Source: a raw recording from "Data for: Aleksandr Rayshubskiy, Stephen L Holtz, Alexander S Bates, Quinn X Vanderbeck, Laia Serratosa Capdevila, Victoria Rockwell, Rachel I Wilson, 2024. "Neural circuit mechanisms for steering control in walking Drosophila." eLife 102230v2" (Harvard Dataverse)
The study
The paper concerns steering control in walking Drosophila. This part of the deposit holds 177 two-photon trials of the central complex, from four experimental and four control flies.

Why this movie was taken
It is one trial of many, from experimental fly 17, and may be uneventful. The collection apparently tests how activating P-EN1 neurons affects E-PG compass neurons. File labels suggest GCaMP6f in E-PG neurons and the ATP-gated channel P2X2 in P-EN1 neurons; controls lack the P-EN1 driver. Top: green is channel 1 (inferred GCaMP6f, brighter with more calcium); magenta is the red detector, source unknown. Bottom: green dF/F of the same field, black-red-yellow-white for 0 to 3.0, relative to each pixel's 20th percentile. Inferred pump puffs (presumably ATP; dose and site unrecorded) at 2.0, 17.1, 27.9, 37.1, 45.7 and 55.0 s. 250 frames, 0.2421 s each, 0 to 60.5 s. Each frame averages 3 volumes of 16 planes, so depths overlap. Smoothed, with no motion correction, so brain movement can alter dF/F. Neuropil, orientation and scale are not given; walking is not shown.

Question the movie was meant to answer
Does the level or position of calcium signal in the green-labelled neurons change over the trial, and is any change related in time to the puffs?

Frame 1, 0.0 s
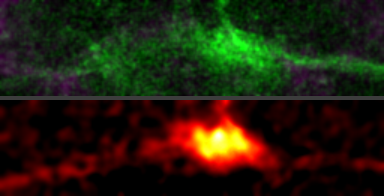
E-PG neurons are the fly's compass cells. In other work, each samples a wedge of the ring-shaped ellipsoid body and projects to the protocerebral bridge and gall, and together they hold one local "bump" of activity whose position tracks heading. Recurrent excitation sustains the bump while broad inhibition suppresses activity elsewhere. P-EN1 neurons combine heading and turning signals in the bridge and return to the ellipsoid body with an angular offset, pushing the bump around as the fly turns. Fly neurons normally lack P2X2, so if P-EN1 cells express it here, puffed ATP should depolarise them directly, and E-PG cells should respond through the circuit by shifting, strengthening or losing their bump.

Before the first puff, the E-PG population already holds one concentrated zone of high calcium: GCaMP dF/F approaches 3 at its core, while the opposite flank of the labelled arch stays near baseline. This looks like a compass bump, probably in the ellipsoid body, though the neuropil is not identified and overlapping depths could merge separate wedges. A thin process leaving the active zone also carries raised signal, consistent with calcium in neurites of the same cells. The lateral process is bright in raw GCaMP but weak in dF/F, so its brightness mostly reflects steady baseline signal.

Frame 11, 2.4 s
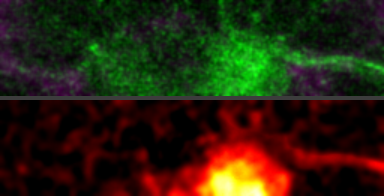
Within about half a second of the first puff, the E-PG activity has relocated. Until 1.9 s the bump stays at the crest of the arch, around the root of the thin process, and only its strength fluctuates. By 2.4 s the crest has fallen to low dF/F, while a broader, strong calcium zone fills the neighbouring flank and runs out of the field, so its full extent is unknown. The thin process loses most of its raised signal as the lateral process gains some, which suggests that a different set of E-PG cells is now active.

This is what P-EN1 excitation would probably do: its offset projections drive neighbouring E-PG wedges while inhibition silences the old ones. The timing fits, but one puff cannot exclude a spontaneous turn. The bright spot on the opposite flank holds its place, arguing against a simple sideways shift of the brain, though the lateral process bends slightly and movement in depth remains possible.

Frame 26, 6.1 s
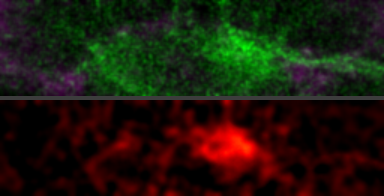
The E-PG response to the first puff is transient: the displaced activity peaks, collapses, and leaves a weaker bump back near its starting wedges. At 2.9 s calcium in the flank exceeds the dF/F scale at the field edge, and the lateral process and a spot at its root brighten with it, suggesting shared activity in those neurites. By 3.6 s the flank has dimmed and activity spreads back to the crest. By 4.4 s both are weak and the process is fading. The crest then partly recovers by 5.3 s while the flank remnant lingers, but at 6.1 s only a modest zone remains around the root of the thin process.

The roughly 1.5 s fall probably combines fading P-EN1 drive with calcium clearance. The return through overlapping positions suggests the network, perhaps guided by heading cues, pulled the bump back, though a fly turning back could look the same. A faint rise on the opposite flank barely exceeds flicker.

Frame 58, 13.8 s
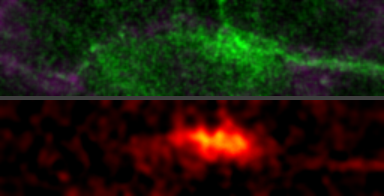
With no puff in this interval, the E-PG bump repeatedly loses and regains strength by itself. Calcium is nearly gone by 7.0 s, jumps to dF/F about 2 in the upper flank by 7.8 s, dips, and recovers at the crest around 8.7 to 9.0 s. The weakening bump then drifts along the crest toward the opposite flank, so its peak near 9.7 s lies beyond the root of the thin process. By 11.2 s only a faint patch remains on that side, and at 12.6 s no clear bump is visible. By 13.8 s a strong, broader zone has returned around the root of the thin process, extending somewhat toward the opposite flank, with a slight rise in the lateral process.

In other work, E-PG bump amplitude varies with the fly's turning speed (PMC5440168), so changing locomotor drive is a plausible cause, and the slow drift could be a small turn. The bump could also have rotated into wedges outside the imaged field. Both flanks and the lateral process stay visible during the dim phase, which argues against gross loss of focus, but not small movements in depth.

These unprompted swings weaken my earlier reading that the fall after 2.9 s reflected fading P-EN1 drive.

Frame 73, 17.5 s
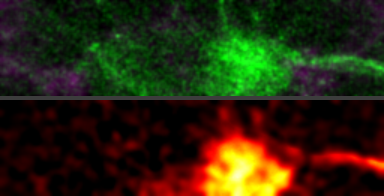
The second puff (17.1 s) is followed within about half a second by the same kind of E-PG response as the first: calcium intensifies and spreads from the crest down the neighbouring flank to the field edge. Before it, the bump strengthened to 14.6 s, almost vanished by 16.3 s, and was back at the crest by 17.0 s. That recovery was probably spontaneous, although the frame may just overlap the puff. By 17.5 s dF/F approaches 3 in the flank, and the crest's far side has gone dark, so activity has shifted as well as grown.

The repeated direction supports offset P-EN1 drive onto adjacent E-PG wedges, with inhibition quieting the others, and makes a chance turn less likely. A turn provoked by the puff could produce the same shift. The lateral process brightens again but arches visibly, so tissue movement probably contributes to its dF/F; movement alone is unlikely to explain the broad raw GCaMP rise in the flank.

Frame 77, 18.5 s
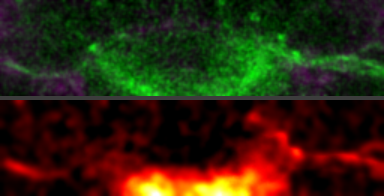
The E-PG activity keeps travelling after the second puff: it peaks in the neighbouring flank, then spreads along the lower arc toward the opposite flank. Flank dF/F exceeds 3 at 17.7 to 18.0 s while the crest fades. By 18.5 s the flank has dimmed, and two strong zones lie along the field edge, one well into the opposite side. The labelled neurites now outline a bowl around a dark centre, which fits part of the ellipsoid body ring.

P-EN1 drive probably recruits successive E-PG wedges, with GCaMP decay leaving a broad trail, though a real turn would look similar. The two peaks might be one wide bump or separate groups of active cells. After the first puff, activity instead fell back toward the crest.

Spots at the root of the lateral process peak at 18.2 s, after the flank. A process on the other side then appears as the original one separates into strands, so depth movement probably contributes there.

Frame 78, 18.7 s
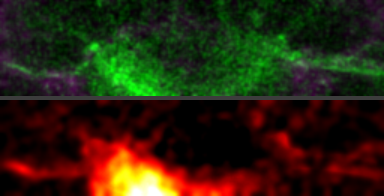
The E-PG bump has now crossed to the opposite flank, continuing the direction it took after the second puff. In a single frame (0.24 s), the two active zones along the lower arc give way to one dominant peak above dF/F 3 on that side, climbing the flank and trailing a weak tail behind it. Raw GCaMP confirms the handover, because the opposite flank brightens while the first one dims.

This fits a travelling bump better than two lasting groups of active cells. The network probably excites the wedges ahead while inhibition silences those behind, a competition that would leave one winner. P-EN1 drive may still be pushing the bump 1.6 s after the puff, but a real turn would look the same.

Neurites follow suit: the first lateral process and its root lose signal, while the opposite process stays raised and now connects to the flank. The abrupt loss along the arc is fast even for GCaMP6f, so a small depth shift may exaggerate it, although the bright spot on the newly active flank barely moves.

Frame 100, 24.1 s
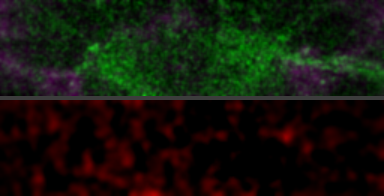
The E-PG bump does not stay strong after crossing, nor does it return to the crest as it did after the first puff; it fades in steps near its new position. The single peak lasts under a second: by 19.7 s the opposite flank has dropped from above dF/F 3 to a weaker band along the lower arc, with two modest peaks. Calcium then rebounds at 20.2 s to about 2 low in the opposite flank, before sinking again by 21.1 s. A weak zone wanders along the lower arc and low opposite flank, flickering until about 23.3 s, and by 24.1 s only faint patches remain.

GCaMP6f clearance can explain the first rapid drop, but neither the rebound nor several seconds of residual signal, so some E-PG cells there probably fired again and then kept firing weakly. Competition had left one winner, but without lasting drive the network did not hold it. P-EN1 drive has probably ended, or the fly has become less active, letting the bump sink. Part of it may also lie beyond the field. Both flanks stay visible in raw GCaMP, arguing against gross focus loss, although the opposite process dims and small depth shifts remain possible.

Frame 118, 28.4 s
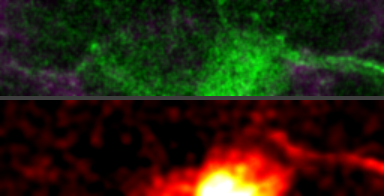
The third puff (27.9 s) is again followed within about half a second by strong E-PG activation in the flank next to the lateral process. Until 27.0 s, only weak calcium lingers in the opposite flank and lower arc. At 27.7 s a modest zone spans the crest and upper first flank, so the bump had probably re-formed there spontaneously, unless that frame slightly overlaps the puff. By 28.4 s dF/F exceeds 3 low in the flank, with a tail along the lower arc, while the earlier zone has faded.

P-EN1 drive therefore probably amplifies E-PG activity as well as shifting it, since the preceding bump was weak. All three responses began near the crest and reached the same flank, so a fixed offset cannot yet be separated from a puff that always favours those wedges, or from a puff-evoked turn. The lateral process brightens too but also sharpens, so depth movement may contribute there; the broad raw GCaMP rise in the flank favours real calcium entry.

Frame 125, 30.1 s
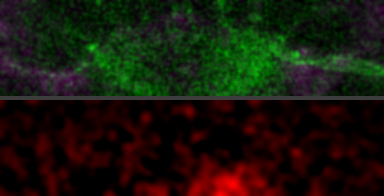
The third E-PG response peaks and collapses almost in place, neither returning to the crest as after the first puff nor crossing to the opposite flank as after the second. Calcium low in the flank stays above dF/F 3 to about 29.2 s, a little over a second after the puff, with a tail along the lower arc that goes no further. It then falls to about 1.4 by 29.6 s, and only a small remnant flickers there at 30.1 s.

The consistent part is thus the onset, probably set by P-EN1 drive. What follows varies, perhaps with the fly's turning, heading cues or locomotor state, so my earlier idea that this drive recruits successive wedges does not hold generally.

GCaMP6f clearance after E-PG firing stops may explain much of the fall. Depth movement probably exaggerates it, because both lateral processes sharpen around 28.9 s, then blur and lose dF/F together. Raw GCaMP still shows both flanks, arguing against gross focus loss.

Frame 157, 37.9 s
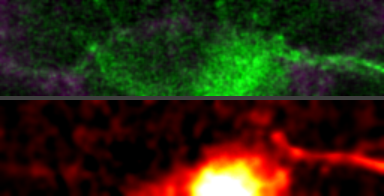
The E-PG network answers a fourth puff (37.1 s) in the same place as the first three: calcium rises low in the flank beside the lateral process by 37.4 s, and by 37.9 s dF/F there exceeds 3, with a weaker tail along the lower arc. Before this, a bump moves without a puff. The remnant of the third response has dimmed by 31.6 s, then activity strengthens low in the flank at 32.1 s to dF/F about 1.2, climbs to the upper flank by 32.6 to 32.8 s, and is nearly gone by 34.0 s. Raw GCaMP shifts the same way. Only weak, patchy activity remains to 36.7 s.

That climb runs opposite to the downward shifts after puffs, so E-PG activity can travel this flank either way, probably with the fly's own turning. The fourth response starts from an almost silent compass and appears directly low in the flank. This favours P-EN1 drive exciting particular wedges, or a turn the puff provokes, over a fixed offset from a visible bump, although a weak bump could have been missed.

The lateral process brightens sharply, probably partly from neurite calcium. It also looks thinner while the opposite process stays blurred, so local movement or tilt in depth may contribute.

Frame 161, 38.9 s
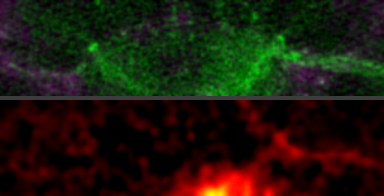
The fourth E-PG response is now winding down where it arose, with no crossing to the opposite flank and no return to the crest so far. Calcium low in the flank holds above dF/F 3 to about 38.4 s, then falls over the next two frames to a smaller zone still near 2 at its core. The upper flank and the tail along the lower arc fade with it, and raw GCaMP dims too. This fall probably reflects weakening P-EN1 drive and GCaMP6f clearance while some E-PG cells keep firing. Because the remnant hugs the field edge, the bump may also be sliding into wedges out of view.

Spots at the root of the lateral process peak near 38.4 s, after the flank's broadest activity, as in the second response. Calcium may rise and clear more slowly in those neurites, but the process splits into strands then and blurs by 38.9 s, so depth movement could shape this lag.

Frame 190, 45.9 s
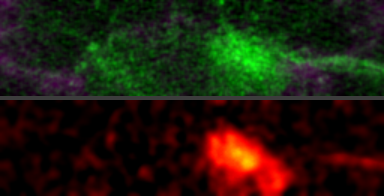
The E-PG network is active again as the fifth puff (45.7 s) arrives, in the upper flank between the crest and the root of the lateral process. Calcium was weak and patchy at 44.7 s, but a zone with dF/F near 1 is already there at 45.7 s, in a frame taken mostly before the puff, so the bump had probably re-formed by itself. Its growth to almost 2 by 45.9 s could be the same rise continuing or P-EN1 drive taking hold. A similar zone preceded some earlier puffs, so puff delivery might even have been tied to bump position, although nothing here tests that.

Before this, the compass switched sides without a puff. A weak remnant of the fourth response stayed low in the flank at 40.1 s, appeared higher, toward the thin process, by 41.3 to 41.6 s, and was gone by 42.3 s. By 42.8 s, 5.7 s after the puff, calcium had appeared low in the opposite flank and along the adjoining arc, with dF/F near 1.8, while the first flank fell to baseline in raw GCaMP too. It faded over about 1.5 s. A turn is the likely cause, with the path hidden beyond the field or jumped. E-PG activity can thus reach the opposite flank unaided, so the crossing after the second puff need not have been driven by P-EN1 cells.

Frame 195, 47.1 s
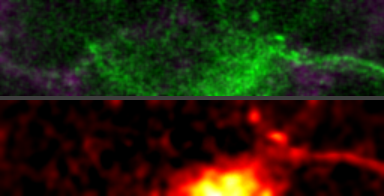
The fifth puff produces the familiar E-PG response: within about 0.7 s, activity moves from the upper flank to the low flank and strengthens. At 46.2 s calcium is already spreading down to the field edge, and from 46.4 to 46.9 s dF/F there exceeds 3 while the upper flank dims. By 47.1 s the core is starting to weaken, with a modest tail along the lower arc and no crossing so far. The upper-flank zone at 45.9 s was therefore probably the starting bump, which P-EN1 drive then shifted and amplified, though a puff-evoked turn could do the same. With start and end positions again so similar, a fixed offset still cannot be separated from favoured wedges.

Spots at the root of the lateral process keep brightening as the flank declines, a lag also seen after the second and fourth puffs. Slower neurite calcium could explain it, but the spots also sharpen in raw GCaMP, so movement in depth, perhaps caused by the puff itself, probably contributes.

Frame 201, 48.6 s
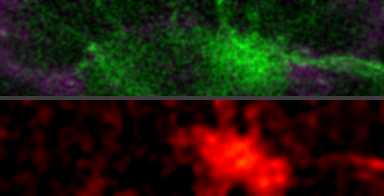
The E-PG bump shrinks low in the flank, then climbs back to near where it started, around the upper flank and the root of the thin process. Calcium at the field edge is still strong at 47.4 s, drops sharply by 47.6 s and by 47.9 s is a smaller zone with dF/F near 1. Activity then broadens up the flank at 48.1 to 48.4 s and centres on the upper flank by 48.6 s at about 1.3, with raw GCaMP brightening and the thin process regaining weak signal.

This resembles the return after the first puff. Once P-EN1 drive wanes, heading cues or the fly's own turning probably pull the bump back, with recurrent excitation keeping it alive. Calcium never falls silent between, and the middle of the flank is active on the way, which favours one weak bump sliding back over a fresh one forming. New signal in the upper flank cannot be slow GCaMP decay, so E-PG cells there probably fired again.

Spots at the root of the lateral process fade by 47.9 s, so their lag was brief; blurring of that process suggests depth movement still contributes.

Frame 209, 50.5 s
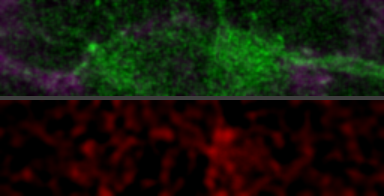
The E-PG network does not hold the bump it rebuilt after the fifth response; the bump fades almost in place between the upper flank and the root of the thin process. At 48.8 s it is still strong, with dF/F somewhat above 1, then it weakens by 49.3 to 49.6 s, flickers up slightly at 49.8 s, and drops to faint patches at 50.3 to 50.5 s. Raw GCaMP dims in the same flank.

No comparable zone appears on the lower arc or opposite flank, so this looks more like falling amplitude than rotation, unless activity moved beyond the field. The stepwise decline over about 1.5 s probably reflects tapering E-PG firing, since GCaMP6f clearance alone should be faster. Recurrent excitation therefore did not sustain the bump by itself, perhaps because the fly settled after a brief movement. Both flanks and the lateral process stay visible, arguing against gross focus loss.

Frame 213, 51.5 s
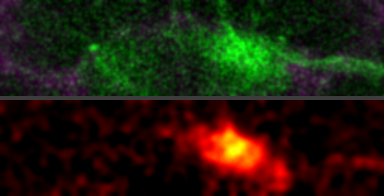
The E-PG network rebuilds a strong bump without a puff, 5.8 s after the fifth and well before the sixth. Calcium is patchy until 50.8 s and only slightly raised at 51.0 s. It then climbs steeply through 51.3 s to a dF/F of about 2 at 51.5 s, with raw GCaMP brightening in the same place. This fast ignition probably reflects renewed locomotor or heading drive amplified by recurrent excitation. The rise stays local, because calcium lower in the flank does not follow it, as inhibition confining the bump would predict.

Active cells centre on the upper flank near the root of the thin process, with a weaker patch toward the lateral process, and activity has not moved to the low flank as after puffs. With dF/F near 3 also reached at the crest at 14.3 s, unprompted bumps can approach evoked peaks, so timing and the strong low-flank activity distinguish puff responses better than amplitude alone. The lateral process gains only weak signal and bends slightly, so movement may contribute there.

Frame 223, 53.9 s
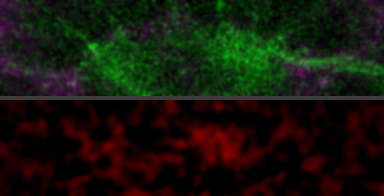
The E-PG network again fails to hold its unprompted bump, which fades over about 2 s without moving to the low flank. dF/F at the root of the thin process falls from about 2 at 51.5 s to near 1 by 52.2 s. The patch toward the lateral process goes too, so the 52.7 s zone is tighter and sits slightly nearer the crest, with a small rebound and raised signal in the thin process. By 53.2 s it is weak, and by 53.9 s only faint, broken signal remains.

The rebound and slow decline suggest that E-PG firing tapers in bouts, rather than stopping at once and leaving GCaMP6f to clear. Locomotor drive probably dropped, leaving recurrent excitation too weak to sustain the bump. The slight drift toward the crest could reflect a small turn or uneven fading.

The opposite flank brightens a little in raw GCaMP at 53.9 s, but its dF/F barely exceeds flicker and its process sharpens, so depth movement may explain it. Just over 1 s before the sixth puff, the compass is weakly active.

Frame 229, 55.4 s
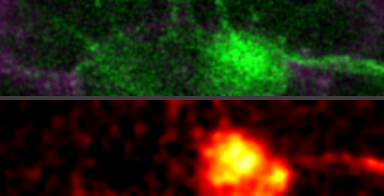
The sixth puff (55.0 s) is followed by fast E-PG activation from a nearly silent compass, as was the fourth. Calcium stays weak and patchy until 54.9 s, with only a faint zone near the crest. By 55.2 s dF/F exceeds 1 around the root of the thin process, and by 55.4 s the core nears 3 while activity spreads down to the field edge, with a second peak near the root of the lateral process. Raw GCaMP brightens in the same flank. The opposite flank dims slightly, which would fit inhibition of competing wedges, although its process also blurs.

P-EN1 drive can therefore probably ignite a bump, with recurrent excitation amplifying it, as well as shift an existing one. The two stages may have different causes: the rise high in the flank coincides with the puff so closely that it could be an unprompted bump like the one near 51 s, whereas the strong low-flank rise comes a frame later, at a delay seen after the other puffs. The lateral process also brightens and sharpens, so movement may contribute there.

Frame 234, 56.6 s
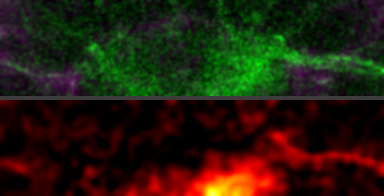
The newly ignited E-PG activity now ends up where it did after the earlier puffs: it slides to the low flank, peaks there and starts to collapse. By 55.9 s, about 0.9 s after the puff, dF/F at the field edge exceeds 3 while the upper flank fades. The peak lasts to about 56.1 s, weakens slightly by 56.4 s as a tail spreads along the lower arc, and falls to little above 2 by 56.6 s, with raw GCaMP dimming too. The remaining core lies a little further toward the arc, with no crossing so far.

Ignition high in the flank, then movement, is what P-EN1 drive pushing a bump around the ring would look like. It does not exclude simple excitation of low-flank wedges that outcompetes a bump already rising above them, since the fourth response appeared low in the flank without that first stage. A puff-evoked turn could also explain it.

The thin process vanishes between 55.6 and 55.9 s as separate spots sharpen above the flank and near the lateral process, so depth movement probably contributes to those neurite signals.

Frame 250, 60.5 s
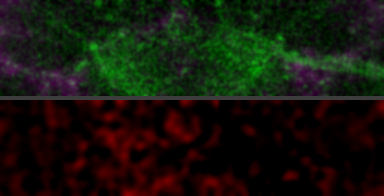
The E-PG network returns to a quiet state after the sixth response, and no bump re-forms before the trial ends. Calcium low in the flank falls from dF/F a little above 2 to a small remnant by 57.3 s and nearly vanishes by 57.8 s, with raw GCaMP dimming too. Signal along the lateral process falls with it, before that process blurs further. GCaMP6f clearance after firing stops could largely explain this fall. A faint rise in the same flank at 59.3 s is gone by 59.8 s, and the weak, patchy signal over the opposite flank at 60.5 s barely exceeds flicker. Locomotor drive was probably low, leaving recurrent excitation unable to rebuild a bump, although activity could lie outside the field.

Over the trial, all six puffs were followed by strong activation of the same low flank, while the aftermath varied. This supports P-EN1 drive shifting and strengthening E-PG activity, but unprompted bumps, possible puff-evoked turns and tissue movement mean that walking data and driverless controls are needed to establish the cause.

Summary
E-PG compass neurons hold a local calcium bump, sustained in other work by recurrent excitation, confined by inhibition, and moved by offset P-EN1 input (PMC5440168). Here the bump probably occupies the ellipsoid body, whose lower arc shows at 18.5 s. It begins at the crest, dF/F near 3 (0.0 s). After each puff (2.0, 17.1, 27.9, 37.1, 45.7, 55.0 s), E-PG calcium rises in the same low flank, exceeding dF/F 3 within about 1 s. The first response falls back toward the crest by 5.3 s. The second crosses to the opposite flank by 18.7 s, rebounds once at 20.2 s and fades there. The third and fourth collapse largely in place. After the fifth, activity climbs back up the flank by 48.6 s. The fourth and sixth start from near silence; the sixth reaches the low flank by 55.9 s and fades by 57.8 s. Between puffs, bumps form, move and fade unprompted, at the crest or upper flank (7.8, 14.3, 51.5 s), climbing the flank (32.1 to 32.8 s) and on the opposite flank (42.8 s), probably with the fly's walking and turning. The network ends quiet (60.5 s).

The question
Yes, both level and position change, and the changes are related in time to the puffs. All six puffs are followed within about 1 s by strong E-PG activation in the same low flank (2.4, 17.5, 28.4, 37.9, 46.4, 55.9 s), and the average rise across the field exceeds that at randomly chosen times. Unprompted low-flank activity reached only about dF/F 1.2 between responses (32.1 s), although bumps elsewhere came close to 3. In one driverless control trial E-PG bumps came and went without reliable puff timing, and in another almost no bump appeared. The movie answers clearly for timing, only partly for cause. P-EN1 drive is the likely explanation, but puff-evoked turns and depth movement remain possible without walking data, two control trials are few, and a bump was already present or rising high in the flank around several puffs. The cropped lower arc also hides part of the bump's path.

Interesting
First, the onset is consistent but the aftermath varies: return (4.4 to 6.1 s), crossing (18.7 s) or collapse in place (29.6 s). The opposite flank also lit up without a puff at 42.8 s, so the crossing may owe more to turning than to P-EN1 drive. I am confident of the variation, unsure of the cause; compare outcomes with walking data across trials, or puff in darkness.

Second, unprompted bumps lose strength almost in place (48.8 to 50.5 s, 51.5 to 53.9 s), suggesting that recurrent excitation alone does not keep E-PG firing high. I am moderately confident, since activity may leave the field; image the whole ring and correlate amplitude with movement.

Third, all six responses reach similar wedges, and the fourth appears there directly from near silence (37.4 s). In three trials of another experimental fly, activity after all 13 puffs also appeared at one place, whatever its position beforehand. This leans toward favoured wedges, perhaps the targets of the P-EN1 cells the puff reaches, over a fixed offset, but the field edge may hide differences; puff with the bump placed at different headings by a rotating visual cue.

